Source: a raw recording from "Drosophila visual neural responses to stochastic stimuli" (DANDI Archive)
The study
The authors altered ion channel expression in single cell types of the fly's motion-detection circuit, to ask how the timing of excitatory and inhibitory inputs relates to the speed tuning of motion detection. Tm3 neurons are excitatory medulla inputs to the direction-selective T4 cells.

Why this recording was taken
It is one of many two-photon recordings, from control and manipulated flies, made to measure responses to visual stimuli. This is a living female with RNAi against the potassium channel slowpoke in Tm3. Tm3 neurons in the optic lobe carry the voltage indicator ArcLight, which dims slightly on depolarisation. There is one greyscale panel of fluorescence (930 nm excitation). The clip is the first 780 of 10060 raw frames, 4 averaged per frame, about 0.31 s apart, 0 to 59.69 s (assuming 13 Hz; the series header says 3 Hz, taken to be an error). Which stimulus was shown, and when, is not stored. The scale is not recorded and the picture may be rotated or mirrored. Frames appear already motion-corrected, so jumps or black margins may remain; bleaching is uncorrected. Averaging and smoothing hide fast signals, and voltage changes may be too small to see. Horizontal stripes or uniform flicker are probably stray stimulus light.

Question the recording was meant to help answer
Does reducing slowpoke in Tm3 change the time course of its voltage responses to visual stimuli, compared with control flies?

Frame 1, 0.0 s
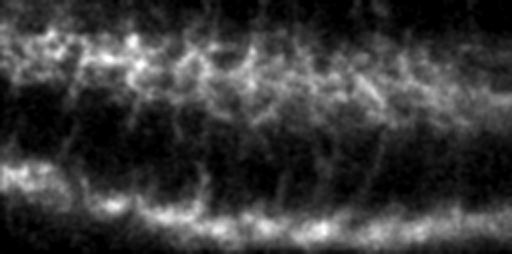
Tm3 neurons relay brightness increments through the fly's medulla, and here they form a repeating array of columnar cells cut along their length. Their fine branches interweave in a broad meshwork, slender neurites cross a nearly label-free gap, and processes gather again in a narrow, beaded layer. Given known Tm3 anatomy, the meshwork is probably the outer arbor, where Tm3 collects L1 and other inputs, and the beaded layer probably holds the M9-M10 terminals that contact T4 dendrites. The frame alone cannot confirm this orientation.

From other work, light lowers L1's inhibitory glutamate release, so Tm3 depolarises and releases acetylcholine onto T4, where it is combined with slower and inhibitory inputs to compute direction. Slowpoke is a calcium-activated potassium channel that helps repolarise membranes. Knocking it down might therefore alter how quickly Tm3 responses rise or decay, and so shift T4's speed tuning.

At this moment the Tm3 array looks structurally intact, with neurites still connecting the two layers. The brighter patches most likely mark denser ArcLight-bearing membrane or better focus rather than more hyperpolarised cells. ArcLight dims on depolarisation, so voltage can be judged only against later frames, and this one cannot show whether the cells are resting or responding.

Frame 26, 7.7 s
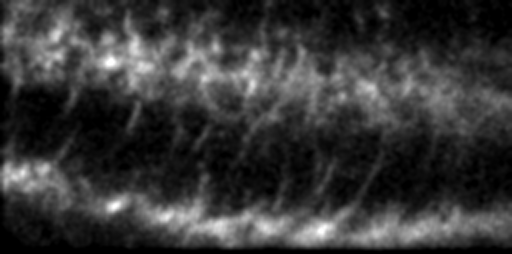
The Tm3 array holds a steady ArcLight level for about 3 s, then dims in both layers as a visual stimulus apparently begins. From about 3.7 s the label-free background, which is probably stray stimulus light, starts to flicker, peaking roughly every 0.8 s. By 6.5 to 7.7 s fluorescence is about 7% lower in the arbor and 11% lower in the terminal layer. Tm3 is excited by light, so part of this fall may be depolarisation, but bleaching or a slow focus change could contribute. A dip for each bright phase cannot yet be resolved.

Movement acts on top of this. Slender neurites crossing the gap become distinct by 1.2 s, weaken around 6.5 s and are clear again at 7.7 s, while fine branches of the meshwork come and go. Membrane cannot grow and retract so reversibly across many columns, so the brain more plausibly carries tilted neurites in and out of focus.

The brightest beads in the narrow layer stay in place, supporting dense ArcLight-bearing membrane, probably presynaptic terminals. Slowpoke's effect on repolarisation remains untested.

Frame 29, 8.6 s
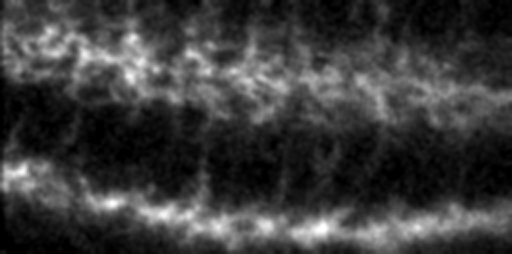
The Tm3 array shifts through the sampled plane again, with no voltage response that can be separated from this shift. At 8.0 s one neurite can be followed out of the meshwork into the gap. By 8.6 s most of the crossing neurites have faded almost to background, yet one toward the middle persists and the terminal beads they approach stay bright. ArcLight dims only slightly on depolarisation, so it could not nearly erase a neurite while sparing neighbouring membrane. Obliquely running neurites leaving the focal plane, probably as the brain moves, explain this better.

The new plane resolves the outer arbor as fine Tm3 branches looping around label-free spaces. Those spaces are probably filled by unlabelled partners, such as lamina terminals and other medulla columnar cells, since neuropil is densely packed. The terminal layer changes less, perhaps because its membrane is dense through depth. The effect of slowpoke knockdown on timing remains unreadable here.

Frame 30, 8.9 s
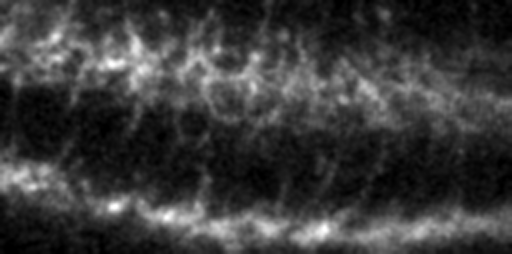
Tm3 neurites come back into the sampled plane within about 0.3 s, so the tissue has probably shifted quickly, and partly reversibly, rather than the cells having changed. Two neurites now leave the meshwork as distinct stubs. One fades partway across the gap, with a faint segment farther along near the terminal layer, as expected of an oblique process only partly in focus. The arbor's loops are rearranged too: one seen at 8.6 s has gone and a ring is clear in a neighbouring region, so these outlines are slices through a three-dimensional arbor, not fixed compartments.

Thin processes also extend from the meshwork away from the terminals. Tm3 cell bodies are known to lie beyond the outer medulla, so these may be fibres leading to them, which modestly supports the proposed orientation.

The main terminal beads hold their places. Such shifts could exceed ArcLight's small voltage signal, leaving any slowpoke effect unreadable.

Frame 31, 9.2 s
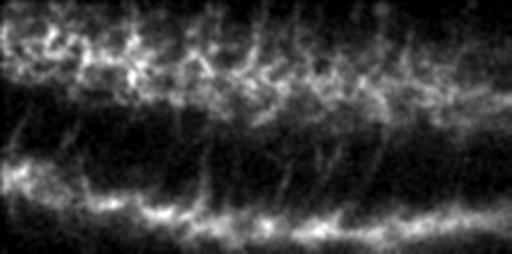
The Tm3 neurons are now sampled along different stretches of their neurites, again with no separable voltage response. The two stubs leaving the outer arbor at 8.9 s have largely gone, while one neurite in a more central column can be followed through much of the gap into the terminal layer. Losses and gains in neighbouring columns within 0.3 s fit oblique processes meeting a shifted focal plane, whereas a shared depolarisation should dim membrane without redrawing it. The ring in the arbor has likewise given way to other branches. Fine branches look crisper, perhaps because the tissue moved less during this averaged frame.

Several thin fibres now extend beyond the arbor, away from the terminals, and one joins a bright branch within it. This strengthens the case that they are Tm3 cell-body fibres, although no soma can be identified and distal arbor twigs remain possible.

The terminal layer largely keeps its beaded pattern, and any slowpoke effect stays unresolved.

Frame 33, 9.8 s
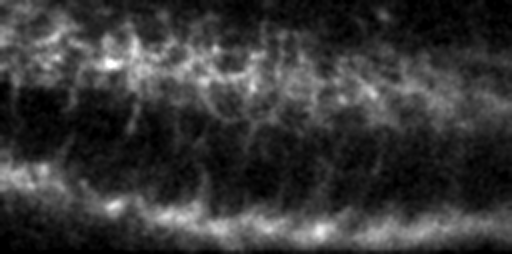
The Tm3 neurons are sampled near their outer arbor again, as at 8.9 s, so the tissue has probably swung back toward an earlier depth rather than responded electrically. At 9.5 s the neurites show faintly on both sides of the gap. By 9.8 s two are distinct as they leave the arbor, while several segments nearer the terminals have weakened. This handover along the neurites is what tilted processes would give as the focal plane moves. The return also points to repeated brain movement, though too few cycles are visible to name its source.

Within the arbor, one patch brightens beside branches that dim, and fine processes now outline rounded label-free spaces along its inner edge. Hyperpolarisation could raise ArcLight fluorescence, but would not redraw branches this way. Several outer fibres are lost too. The terminal layer keeps its course but some beads dim, so it is less immune to the shift than earlier notes implied. Slowpoke's effect remains unreadable.

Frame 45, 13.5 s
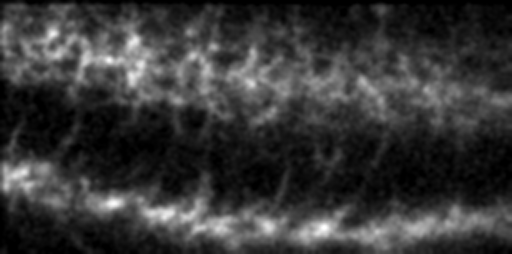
The Tm3 array holds nearly one depth from about 10 to 13 s, and a stimulus-linked voltage response can now be seen. The background keeps flickering about every 0.8 s, probably as stray stimulus light rises and falls. Whenever it brightens, arbor and terminals dim together, by about 2% and 4.5% either side of their mean. Extra stray light should make both layers brighter, so the fall is more likely ArcLight dimming as Tm3 depolarises to light, carried from input arbor to output sites. An instrument effect cannot be fully excluded without a voltage-insensitive marker.

The calm stretch also shows the wiring. Between 11.1 and 12.3 s several parallel, tilted neurites cross much of the gap, and one can be followed to the terminal layer beside a bright bead. These are probably Tm3 axons, although in the connectome Tm3 processes in M10 do not match individual columns precisely (PMC5435463).

By 13.5 s the tissue has shifted abruptly: arbor outlines are redrawn and one prominent stub is nearly lost. Brain movement therefore looks episodic. Without a control, slowpoke's effect on this response is untested.

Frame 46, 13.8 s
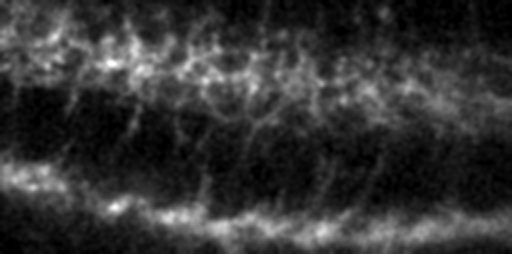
The Tm3 neurites leaving the outer arbor return to the sampled plane within 0.3 s, so the displacement at 13.5 s was probably brief and partly undone. A faint stub at 13.5 s is now a distinct neurite reaching well into the gap, while a segment nearer the terminals in a more central column has nearly vanished. Such opposite changes fit tilted processes crossing a moving focal plane, not a voltage change shared by the array.

The new plane gives a useful view of Tm3 structure: near the middle, curved branches along the arbor's inner edge appear to converge on one neurite heading toward the terminals. This is the layout expected if inputs gathered by several branches feed a common axon, although branches of neighbouring Tm3 cells could overlap here.

The main terminal beads keep their places, and some look slightly dimmer. With the tissue still moving, that dimming cannot be read as depolarisation, so slowpoke's effect on timing remains untested.

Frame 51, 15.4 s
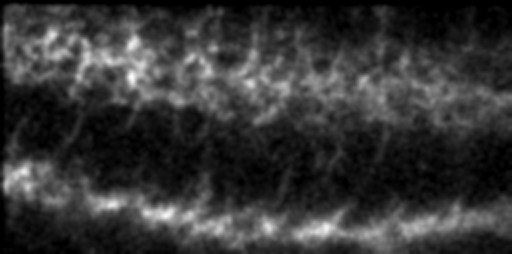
The Tm3 array settles near one depth for about 1.2 s, and the light-linked dimming continues before the brain jumps again. At 13.8 and 14.5 s, when stray stimulus light in the background is strongest, arbor and terminals are both dimmer than in the frames between. This is the direction expected if Tm3 depolarises at each bright phase, though so few cycles add only modest support.

The same arbor branches persist through the hold. One tilted neurite can be traced through much of the gap to a bright terminal patch, clearest around 14.2 to 14.8 s, which strengthens the case that these are Tm3 axons supplying the inner layer.

By 15.4 s, within one 0.3 s step, that axon is reduced to a segment nearer the arbor, while a neurite toward one edge of the array appears. The arbor loses its brightest patch and new dark margins support displacement. One compact terminal bead becomes a longer patch beside a brighter neighbour, so earlier notes overstated how fixed the beads are. Such changes exceed the light-linked dimming, so slowpoke's effect on timing remains unresolved.

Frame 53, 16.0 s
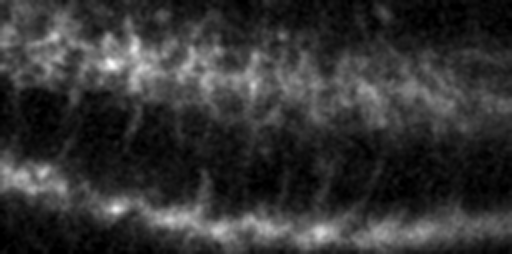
The Tm3 array holds the plane reached at 15.4 s for only about one more frame, then shifts again by 16.0 s, probably as the brain moves partly back. The dark correction margins disappear at the same step, consistent with the displacement reversing.

At 15.7 s the distal fibres, including one running into a bright arbor branch, are still distinct. By 16.0 s most are lost and the arbor's looping branches are redrawn, with a new bright patch between two older ones. In the gap, two neurites toward the edge stay traceable just inside the arbor, while farther along the array, segments that lay midway now appear closer to the terminals. This again fits tilted axons being cut at new points. One short process flaring into the terminal layer persists throughout, so it may run more nearly within the plane.

Terminals keep their course, but several beads dim or change shape together with this shift. That dimming cannot be assigned to depolarisation, so slowpoke's effect on timing remains untested.

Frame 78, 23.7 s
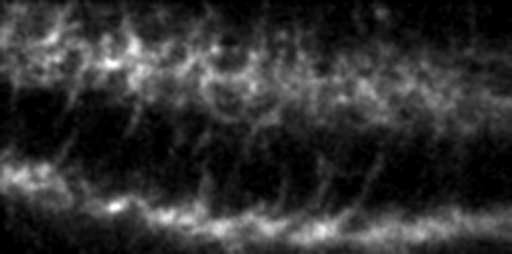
The Tm3 array dims and recovers in step with the flickering stimulus light through its longest calm stretch so far. Each time the background brightens, about every 0.8 s, the arbor falls by roughly 2% and the terminals by roughly 4%. The regularity, and the array's near-constant depth from about 18.5 s, make movement an unlikely cause. Tm3 cells are therefore probably depolarising to each bright phase, which would release acetylcholine onto T4 at the same rhythm. The terminals' larger change may reflect stronger depolarisation or less unresponsive label.

Both layers have also sunk by another 8 to 10% since about 10 to 13 s. Bleaching, slow focus drift or sustained depolarisation could all contribute.

Stability clarifies the wiring. The same branches keep enclosing two adjoining rounded spaces mid-array. Toward one edge, two aligned neurite segments nearly join across the gap at 21.2 s, so they are probably one Tm3 axon dipping out of focus midway. Farther along, a tilted axon reaches a bright terminal patch by 19.7 s and again at 23.7 s.

No control fly is shown with this flicker, so slowpoke's effect on timing remains untested.

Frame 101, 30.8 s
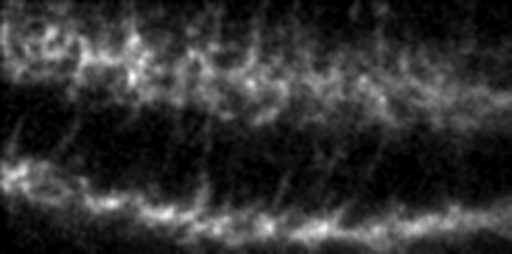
The Tm3 array gives its clearest light-linked response so far, during a hold between two brain movements. From about 25 to 30 s, arbor and terminals dim by roughly 3% and 5% each time the background stimulus light peaks, with the anticorrelation stronger than before. That fits Tm3 depolarising to every bright phase, with input and output layers in step at this frame rate.

The hold did not run unbroken from 18.5 s. At 24.0 s the brain is briefly displaced: the frame blurs, the prominent neurite stub below the arbor shortens and arbor outlines change, then the earlier view is back by about 24.9 s. Another shift begins around 30.5 s. By 30.8 s the arbor's brightest patch has given way to a band joining two neighbouring branches, and the stub beside it is almost lost.

The new plane adds to the wiring evidence. Near one edge, a lower neurite segment now reaches almost up to the arbor, supporting the idea that the two aligned pieces are one Tm3 axon. Mid-array, a faint neurite lines up with the process flaring into the terminal layer.

Slowpoke's effect still needs a control with the same stimulus.

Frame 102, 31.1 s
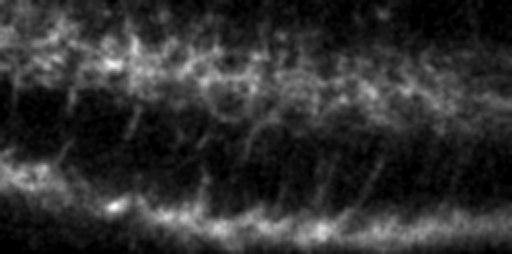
The Tm3 array shifts again within 0.3 s, probably swinging back toward the depth it held before 30.8 s, since neurite stubs leave the outer arbor and rounded label-free spaces reappear mid-array. The excursion was therefore probably brief, another episodic brain movement.

Toward one edge, a stub at the arbor and a segment near the terminals are now distinct, with a break between them where a neurite was visible at 30.8 s. Together the two planes cover most of one path, strengthening the case for a single tilted Tm3 axon. Mid-array, a branch curves from the arbor's inner edge into the gap, again suggesting that arbor branches feed an axon. Farther along, another axon can be followed into the terminal layer beside a bright patch.

One terminal patch sharpens into a compact bright bead while others dim or blur, so no shared voltage change can be separated from displacement, and slowpoke's effect on timing remains untested.

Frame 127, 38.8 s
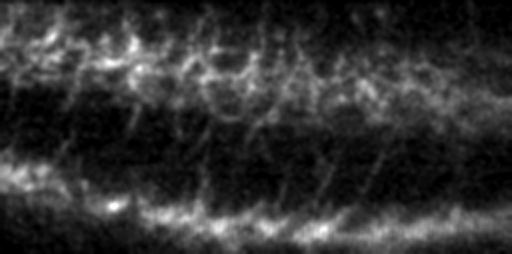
The Tm3 array keeps responding to the flickering light until about 36.3 s, then brightens when the flicker stops. From 31.4 to 36 s the arbor and terminals dim by about 3% and 4% at each bright phase. Once stray light turns steady, this beat disappears and both layers gain about 5 to 7% by 37.5 to 38.8 s. Simple bleaching cannot recover, so at least part of the earlier slow fall was probably tied to stimulation, through sustained depolarisation or an acid shift, since ArcLight is pH-sensitive. Slow focus drift remains possible.

A displacement at 36.0 to 36.6 s accompanies this change. At 36.3 s the prominent stub below the arbor fades and two axon segments almost vanish, and by about 37 s they are back. Repeated returns to nearly the same view suggest that the brain springs back to a preferred position, although the cause is not visible.

By 38.8 s the two rounded spaces mid-array are sharply outlined. Beside them, an oblique branch can be followed from the arbor into the gap, further support for arbor branches feeding an axon. Slowpoke's effect on the response still lacks a control.

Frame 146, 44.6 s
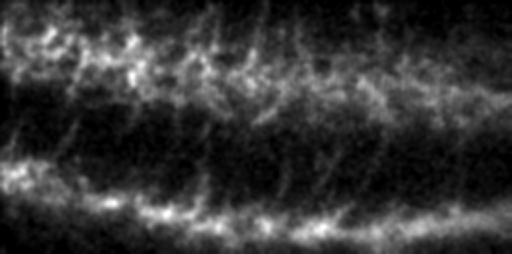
The Tm3 array goes on recovering its ArcLight signal with no regular light-linked beat, until the brain moves at 44.0 s. Between 38 and 43.7 s the arbor brightens by about 5% and the terminals by about 3% more. Stray light rises again for nearly a second around 42.5 s, but arbor and terminals do not clearly dim together. That stimulus may have missed these cells' receptive fields, and it argues against stray light simply depressing the bright signal.

The same arbor branches enclose the two rounded spaces until about 43.7 s. From 44.0 to 44.6 s those outlines break up, the prominent stub below the arbor nearly fades, and several fibres beyond the arbor become more distinct. The stub faded in the 36.3 s excursion too, so the tissue may often move along a similar path.

Near one edge, the lower neurite segment now reaches higher, but its upper end lies beside the tip of the arbor stub rather than in line with it. This weakens the earlier claim that they are one axon: they may be neighbouring Tm3 axons, or one that bends. Slowpoke's effect on timing remains untested.

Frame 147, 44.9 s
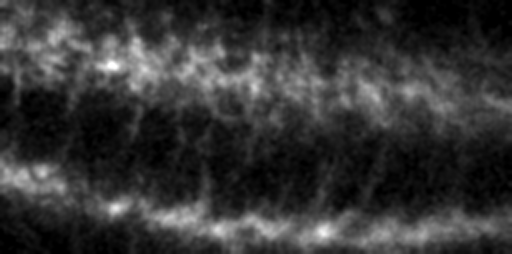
The Tm3 array has probably swung most of the way back within 0.3 s, so the excursion that began at 44.0 s lasted about a second before the brain moved toward its preferred position. The prominent neurite stub below the arbor returns and two rounded label-free spaces reappear mid-array. Most fibres beyond the arbor fade, but movement has blurred this frame, so their loss need not mean that they have left the plane.

Near one edge, the lower neurite segment has almost vanished, but a faint trace now lies roughly below the arbor stub's tip. One bending axon is therefore still possible, though the trace is too weak, in a blurred frame, to decide against neighbouring axons.

An arbor patch becomes the brightest while adjacent branches dim, and one terminal bead spreads into a dimmer band. The terminal layer is dimmer overall, most strongly toward one end of the array, which fits a shift and blur better than a shared depolarisation. Slowpoke's effect on timing remains untested.

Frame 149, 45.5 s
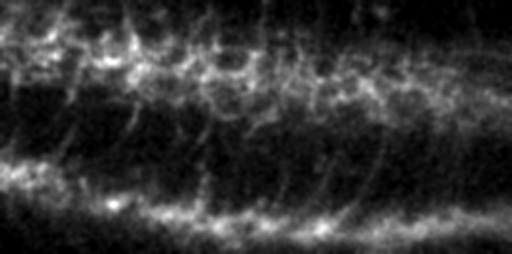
The Tm3 array comes to rest over about 0.6 s, so the brain has probably settled after its excursion, and the arbor again outlines rounded label-free spaces with crisp branches. Distal fibres and axons sharpen together, as expected once the tissue stops moving, and one fibre runs straight into a bright arbor branch.

Toward the far side of the array, one curved axon can now be followed from just below the arbor to a bright terminal bead, having gained its lower stretch at 45.2 s. This is among the clearest evidence so far that Tm3 axons feed these terminals. Near the opposite edge, the lower segment returns with its upper end still beside the arbor stub's tip, which again favours neighbouring axons, or a bend.

The main terminal beads hold their places, and brightening tracks sharper focus, so no voltage response can be separated in these few frames and slowpoke's effect stays untested.

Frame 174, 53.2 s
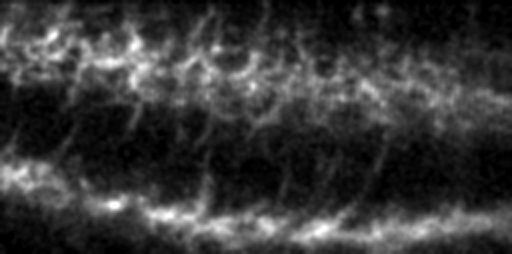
The Tm3 array stays near one depth through most of these 8 s without the beat seen under flickering light. Background light is nearly steady, arbor and terminals no longer dim in antiphase with it, and both stay brighter than during the flicker. This quiet is useful: the rhythmic dimming belonged to stimulation and is not a property of resting cells or of the recording. Smaller or briefer responses could still be hidden.

One brief displacement interrupts the hold. At 52.9 s arbor outlines change and the frame blurs, and by 53.2 s the usual view has returned. A flash of stray light falls in the same frame, so any response there cannot be separated from movement.

The hold helps with the disputed path near one edge. The lower segment's upper end stays beside the arbor stub's tip in the clear views, even when the stub lengthens at about 49 s. This favours neighbouring Tm3 axons over one axon, although a bend remains possible. Toward the far side, the curved axon weakens around 48 s but returns, still leading to the same bright terminal.

Slowpoke's effect on timing remains untested.

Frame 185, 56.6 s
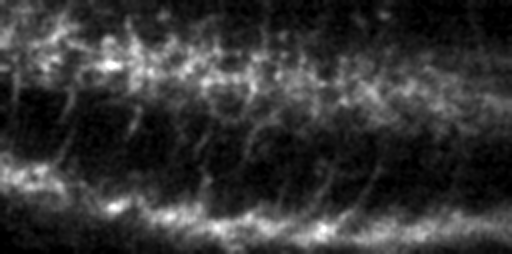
The brain probably holds its preferred position until about 55.4 s, jumps by 56.0 s and by 56.6 s has come only part of the way back, or past it, because the Tm3 array is now cut differently from before. At 56.0 s the prominent stub below the arbor shrinks and a dark correction margin appears. By 56.6 s the stub is back, but as a piece detached from the arbor. Several distal fibres mid-array are lost, while another axon at the array's edge emerges from the arbor and crosses much of the gap.

The new plane shows a mid-array branch curving from the arbor's inner edge well into the gap, its clearest course yet, supporting arbor branches feeding an axon. Near the edge, the lower segment reaches almost to the arbor at 56.0 s, then again ends beside the returning stub's tip. That favours neighbouring axons, though a bend remains possible.

The main terminal beads persist and no shared dimming stands out, so slowpoke's effect on timing remains untested.

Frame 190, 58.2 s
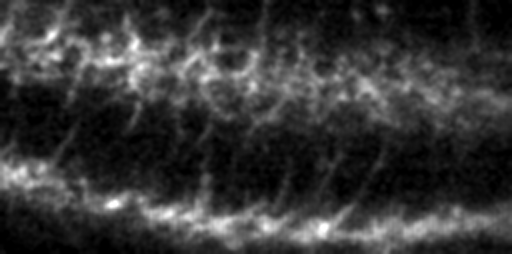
The brain probably completes its return between 56.6 and 56.9 s and then rests near its preferred position, since the Tm3 array is redrawn in that one step and changes little afterward. The stub that looked detached at 56.6 s now starts closer to the arbor, the rounded label-free spaces re-form mid-array, and the axon at the extreme edge drops out of the gap. So 56.6 s was a passing view during recovery, not a new resting depth.

By 58.2 s the distal fibres are distinct again, one leading into a bright arbor branch. Toward the far side, several parallel tilted axons cross the inner gap, and one is followed from about 57.2 s onward into the brightest terminal bead, reinforcing that link. Near the edge, the lower segment still ends beside the arbor stub's tip, again favouring neighbouring axons.

Arbor and terminals show no shared, lasting dimming through this rest, so any Tm3 response stays below what is visible and slowpoke's effect on timing is untested.

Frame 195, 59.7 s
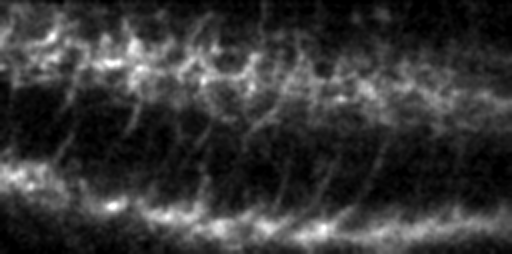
The Tm3 array stays near the brain's preferred position to the end of the clip, with no light-linked beat and only small, partly reversible shifts. The same branches enclose the rounded spaces mid-array, while the lower segment near one edge nearly fades at 58.8 s and then returns, still offset from the arbor stub.

The last view adds to the wiring evidence. Mid-array, a process can now be followed obliquely from the arbor's distal part, through the meshwork and into the gap. It may be one Tm3 cell's main neurite, from which arbor branches arise, though overlapping neighbours could give the same line. Toward the far side, the brightest terminal bead dims and broadens as its axon becomes less continuous, which a small focal shift explains better than depolarisation.

Over the minute, arbor and terminals dimmed together during the flicker from about 4 to 36 s, in a beat and as a slow fall. They end about 15 to 18% above their level at 32 to 36 s, though still below the start. Tm3 responses to light were therefore probably visible, but without a matched control, slowpoke's effect on their timing remains untested.

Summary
Tm3 neurons carry brightness-increment signals from the outer medulla toward T4 dendrites. Here a broad meshwork, probably the outer input arbor, is joined by tilted axons across a sparsely labelled gap to a beaded layer, probably the M9-M10 output sites. This orientation is inferred from known anatomy.

The cells probably responded to light. From about 4 to 36 s the label-free background flickered about every 0.8 s, most likely stray stimulus light. All along the array, arbor and terminals dimmed whenever it brightened, by about 2% and 4% either side of the mean (roughly 4% and 6% after subtracting the stray light). The beat was absent before the flicker and after it ended. Both layers also fell slowly by about a quarter, then recovered partly from about 37 s.

The brain moved as well. Displacements at about 8.6, 13.5, 15.4, 24.0, 30.8, 36.3, 44.0, 52.9 and 56.0 s redrew arbor loops and made neurites vanish, and each was largely undone within a few seconds at most. Calm stretches let several axons be followed toward bright terminal beads.

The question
This movie shows a probable Tm3 voltage response but does not answer whether slowpoke knockdown changes its time course. Dimming in antiphase with the light is what ArcLight should do in cells that depolarise to brightening. Stray light alone would brighten the cells, tissue shifts did not follow the rhythm, and a stray-light rise near 42.5 s brought no clear common dimming, so a fixed instrument effect is unlikely. A voltage-insensitive marker would settle it. At 0.31 s per frame there are fewer than three samples per cycle, so rise and decay cannot be read, and even the 0.8 s period could be aliased. The control clips examined, from other parts of their recordings, do not contain this flicker. Matched traces could be made by folding the unaveraged frames on the stray light, excluding displaced frames, and comparing control flies under the same stimulus.

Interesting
1. The slow dimming ended when the flicker ended. In cultured cells ArcLight falls 30 to 40% for a 100 mV depolarisation (PMC4242678), so a fall of a quarter from voltage alone would need an implausibly large sustained depolarisation. Acidification in active cells, bleaching with partial recovery or slow focus drift may add to it. The timing is clear, the cause is not. Imaging a voltage-insensitive pH sensor in Tm3 under the same flicker would test this.

2. The brain repeatedly springs back to a preferred position. Muscle contractions or gut movements may displace it against elastic tissue. I am fairly sure of the returns, unsure of the cause. Filming leg, proboscis and abdominal movement while imaging would test this.

3. Rounded spaces recur at the same places in the arbor (9.8, 23.7, 59.7 s). Unlabelled columnar partners, such as L1 terminals, could fill them. In M9-M10, Tm3 processes are known to lie between the columns marked by Mi1 (PMC5435463), so similar gaps in the outer arbor are plausible. Labelling L1 in a second colour would test it.

